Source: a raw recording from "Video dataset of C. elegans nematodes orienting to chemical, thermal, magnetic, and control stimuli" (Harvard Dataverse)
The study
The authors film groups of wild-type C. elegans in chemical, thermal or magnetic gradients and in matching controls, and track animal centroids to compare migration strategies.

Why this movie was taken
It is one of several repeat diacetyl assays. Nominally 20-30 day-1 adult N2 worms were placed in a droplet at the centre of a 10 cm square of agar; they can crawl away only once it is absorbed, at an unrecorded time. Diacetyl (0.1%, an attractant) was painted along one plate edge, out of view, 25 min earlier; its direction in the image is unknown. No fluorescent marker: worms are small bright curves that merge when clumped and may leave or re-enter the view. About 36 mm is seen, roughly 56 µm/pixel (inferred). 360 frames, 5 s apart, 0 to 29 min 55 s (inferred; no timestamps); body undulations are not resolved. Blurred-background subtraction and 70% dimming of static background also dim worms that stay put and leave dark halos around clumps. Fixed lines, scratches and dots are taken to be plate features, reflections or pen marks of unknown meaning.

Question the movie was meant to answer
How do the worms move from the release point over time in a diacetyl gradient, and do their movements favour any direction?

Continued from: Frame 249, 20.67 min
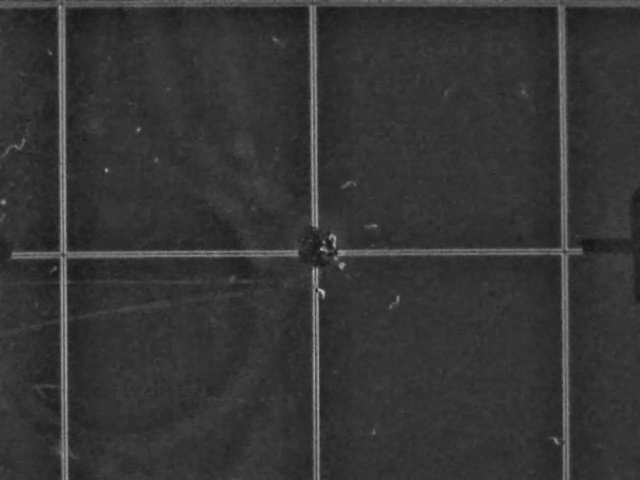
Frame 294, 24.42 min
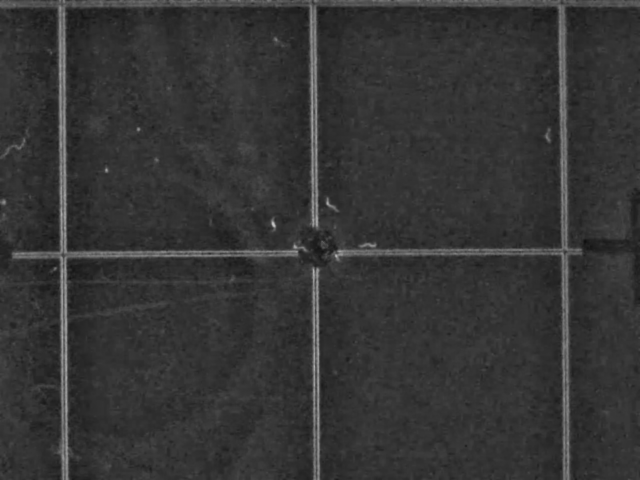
The held group has now almost entirely broken up. The knot opens into separately bent bodies by 21.34 min, and by 22.50 min few are visible at the release site. Several reappear at 23.17-23.84 min, and at least two worms can be followed crawling back to the site from several millimetres away, but they no longer form a compact mass. Two that touch end to end near 22.5 min part again within about 20 s. Residual liquid therefore probably binds few, if any.

The visible population falls from about nine free adults to roughly four, partly because worms leave the view. Three go by the upper right between 21.1 and 21.8 min, two across the right edge and one across the top, the last after about two counterclockwise turns. Yet others enter from below, on both sides of the vertical line, and up to five occupy the lower half at 22.50 min; most have gone by 23.84 min, two of them back across the bottom edge. Near the site, worms remain or keep returning, as local search might produce. One on the left appears curled at 21.34 min, probably reorienting.

At 24.42 min, two or so lie left of the vertical line and one far up-right, which doubled back once on its way. Right-side occupancy is weaker, but partly because rightward worms have left; unknown tracks outside the view could hide or mimic drift toward diacetyl.

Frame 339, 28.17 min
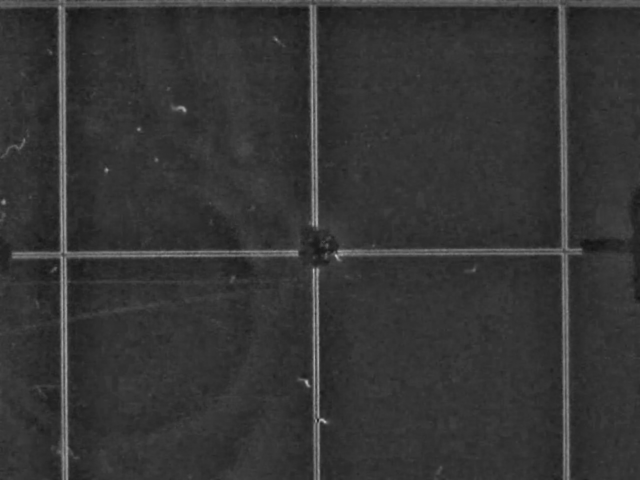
The capillary trap now appears spent. Two bodies tangle at the release site's left rim at 25.00 min but are gone by 25.67 min. Another worm crosses the bare site at 26.34 min and is gone by 26.92 min, and no clump re-forms, so adults can probably meet or pass over it without being held. The mark on the site's lower-right rim never changes, so it is probably a plate feature or an immobile animal, and I should not have counted it among the free worms.

About five to seven adults stay visible, and some circle instead of travelling. One just right of the site, if correctly linked, makes nearly four clockwise turns from 24.75 to 28.08 min, spending 39 mm of path to net under 5 mm. Another in the lower left makes about one and a half clockwise turns in the last two minutes, 30 mm of path for about 4 mm net. Repeated turning in one sense suggests a sustained dorsal or ventral bending bias; it is not how a worm climbs a gradient efficiently. Others travel: one nets about 4 mm up-left after 27.50 min, and worms enter from the bottom, right and top edges as well as leaving. Four of about five worms lie in the lower half at 28.17 min, but with circling animals and two-way traffic this is weak evidence of drift.

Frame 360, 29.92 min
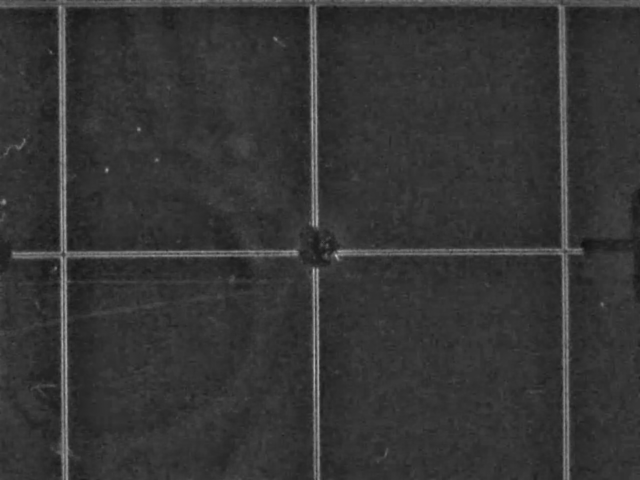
The group has now dispersed, leaving only individual adults that still run and turn. The release site stays empty and recaptures no one, which supports a spent liquid trap. About five worms were visible at 28.17 min, but only about two are clear by 29.92 min.

Their last moves diverge. The upper worm runs right, climbs about 5 mm, then swings left at roughly 0.23 mm/s and is lost along the top edge. Two lower ones go past the bottom, including the worm that had been circling on the lower left. Another near the vertical line, if correctly linked, completes about one and a half clockwise turns across the line and back, netting about 4 mm from some 24 mm of path. On the right, two animals shuttle up and down before one heads up-right.

Such turning resembles undirected search or a fixed bending bias, though a biased random walk would also include some of it. This movie shows trap-delayed dispersal with shifting occupancy. Without the source direction or tracks beyond the view, chemotaxis is neither demonstrated nor excluded.

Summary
Each adult crawls on dorsoventral waves of body-wall muscle. From other work, AWA neurons sense low diacetyl through ODR-10 and AWC neurons respond when it falls; downstream circuits adjust turning so that a worm climbs the gradient [PMC6054637]. Here, release from the droplet dominated the first half. At least four adults crawled freely by 0.25 min, at roughly 0.15-0.25 mm/s, while contact and probably residual liquid held the rest in a flexing clump. Single worms slipped away from about 3.4 min, the clump splayed and regathered repeatedly from about 5 min, and worms passed both ways between it and open agar. About eight were free at 13.58 min. The mass opened into a loose ring at 16.09 min, regathered in part, then mostly dispersed between 17.50 and 24.42 min; no clump re-formed after 25.67 min. Free worms mixed runs of up to about 0.3 mm/s with doubling back, loops and probable omega turns. Few remained visible by 29.92 min, many having crossed the edge of the view; some worms also came in.

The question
Partly answered. The movie shows how the worms left: a few early, most after a delay, along individually turning paths. Their positions were lopsided: about three quarters of free-worm sightings lay in the right half, and tracked worms left by the right, top and bottom edges but none by the left. It does not show that they favoured the diacetyl. Many early exits came from the clump's right side, headings conflicted (14.67 min), several worms turned back or circled, and some entered again from below. In two no-stimulus controls groups were lopsided too, one with about 80% of sightings on the left and no rightward exit, the other mostly up and right with no exit at the bottom, and crawling speeds matched those here. A skew of this size can therefore arise without odour. With the source direction unknown and worms lost beyond the view, chemotaxis is neither demonstrated nor excluded.

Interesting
Worms repeatedly returned to the release group, clearest around 7.4, 8.7, 13.83 and 16.92 min. This could be chance contact followed by capillary recapture, or attraction to cues left by other worms; indole ascarosides attract wild-type hermaphrodites [PMC3254649]. Two no-stimulus controls also held a clump that loosened slowly, so diacetyl is not needed for the holding. Returns are fairly certain; their cause is not. Compare return rates to a worm-free wet spot, a dry spot and a spot conditioned by worms.

Several adults circled. If correctly linked, one made nearly four clockwise turns (24.75-28.08 min, 39 mm of path netting under 5 mm) and another about two counterclockwise turns (18.8-21.6 min). Each kept one sense, which suggests an individual dorsoventral bending bias rather than odour steering. Confidence is moderate. Track single worms, noting which side they lie on, with and without diacetyl, and test whether curvature persists.

Free adults differed in search mode: the upper worm netted only about 2.3 mm in 80 s by 9.92 min while another ran at about 0.27 mm/s. This could reflect different times since release or food, or stable individual differences. The contrast is fairly clear; the cause is a guess. Release singly held worms at known times and film them repeatedly, including *odr-10* mutants.

